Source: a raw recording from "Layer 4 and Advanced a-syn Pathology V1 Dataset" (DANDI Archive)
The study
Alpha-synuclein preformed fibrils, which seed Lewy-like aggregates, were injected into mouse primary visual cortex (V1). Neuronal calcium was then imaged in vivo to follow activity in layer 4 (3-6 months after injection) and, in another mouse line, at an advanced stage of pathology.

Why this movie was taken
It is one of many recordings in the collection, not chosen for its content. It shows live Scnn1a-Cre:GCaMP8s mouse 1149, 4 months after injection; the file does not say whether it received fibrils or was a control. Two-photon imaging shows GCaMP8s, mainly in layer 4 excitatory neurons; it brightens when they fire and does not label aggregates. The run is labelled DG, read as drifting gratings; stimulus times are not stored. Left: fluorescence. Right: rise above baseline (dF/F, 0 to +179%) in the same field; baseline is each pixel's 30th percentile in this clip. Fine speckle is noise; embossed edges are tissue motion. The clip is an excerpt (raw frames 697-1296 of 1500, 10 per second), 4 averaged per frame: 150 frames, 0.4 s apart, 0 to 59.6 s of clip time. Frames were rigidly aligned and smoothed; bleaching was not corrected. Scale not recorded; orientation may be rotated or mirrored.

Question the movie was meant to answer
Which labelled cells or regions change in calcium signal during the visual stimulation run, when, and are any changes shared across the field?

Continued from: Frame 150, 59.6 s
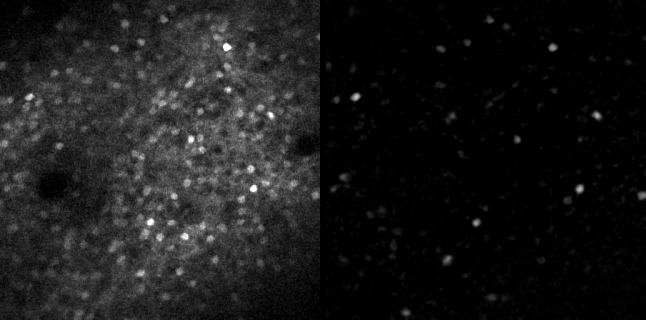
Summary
Layer 4 excitatory neurons of visual cortex, main targets there of thalamic input, admit calcium when they spike. GCaMP8s reports it as soma brightening, while neuropil pools signal from dendrites and axons. The active set was sparse and kept changing: about 20 neurons stood well above their surroundings at 17.6 s, 32 at 41.6 s and one or two at 48–50 s. A small group built up from 0.4 s, a broader episode came at 6.4–7.2 s, and two bouts followed at 8.4–10.4 and from 12.8 s. A local group fired strongly near the smaller vessel at 15.6–18.8 s, with the most regional neuropil rise. After a lull at 24–25.6 s one neuron jumped by 27.6 s and stayed bright for about fifteen seconds, and a scattered set switched on at 32.8–33.2 s. Activity peaked at 42.4 s, decayed to near silence by 47.6 s, restarted at 52.4 s and peaked again at 57.2 s. Field-wide neuropil rises recurred throughout. Small brain movements occurred at 1.6, 21.6, 26.4–27.2 and 42.8–44.4 s, but quiet somata did not dim as neuropil rose, so most of these rises are probably real.

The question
Partly answered. Individual somata clearly change: the neurons near the smaller vessel at 15.6–18.8 s, the one beyond the lower cluster from 27.6 s, the mid-field cell at 38.8 and 42.0 s and the cell near the smaller vessel from 52.4 s. Changes are also shared. Neuropil rises and falls across the field, with a different spatial pattern each time, and soma onsets cluster more than independent timing predicts, notably at 20.4–21.2, 32.8–33.2 and 54.8–55.6 s. Such rises need not be visual: a spontaneous-activity run of this mouse shows them too, and stimulus-independent neuropil activity in layer 2/3 of V1 is coherent over at least 200 µm (PMC5519560). Without stimulus times or treatment, nothing can be assigned to gratings or pathology.

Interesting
1. Turnover of the active set: the neurons active before 23 s and those active at 33–46 s are largely different, and some early ones return weakly at 56–59 s. The resting view in quiet moments changes little, so drift of the plane explains only a small part. Different tuning or shifting ensembles could. Confidence is moderate. Test: correlate cells across repeated gratings of known orientation, with axial motion corrected.

2. Prolonged activity: the neuron beyond the lower cluster stayed at the top of the display range from 27.6 to 42.4 s. This probably reflects sustained or repeated spiking, from arousal, tuning or altered excitability; in layer 2/3, fibril-seeded pathology raised spontaneous activity and synchrony (PMC8643497). Confidence is moderate for spiking, low for any cause. Test: record locomotion and pupil, then compare fibril-injected with control mice.

3. Strand-linked structures: a soma and an elongated structure changed in opposite directions at 37.6–42.4 s, although both rose together earlier. They could be separate cells, or a soma and dendrite with different calcium. Test: a z-stack with a calcium-independent fill, then fast volumetric imaging.

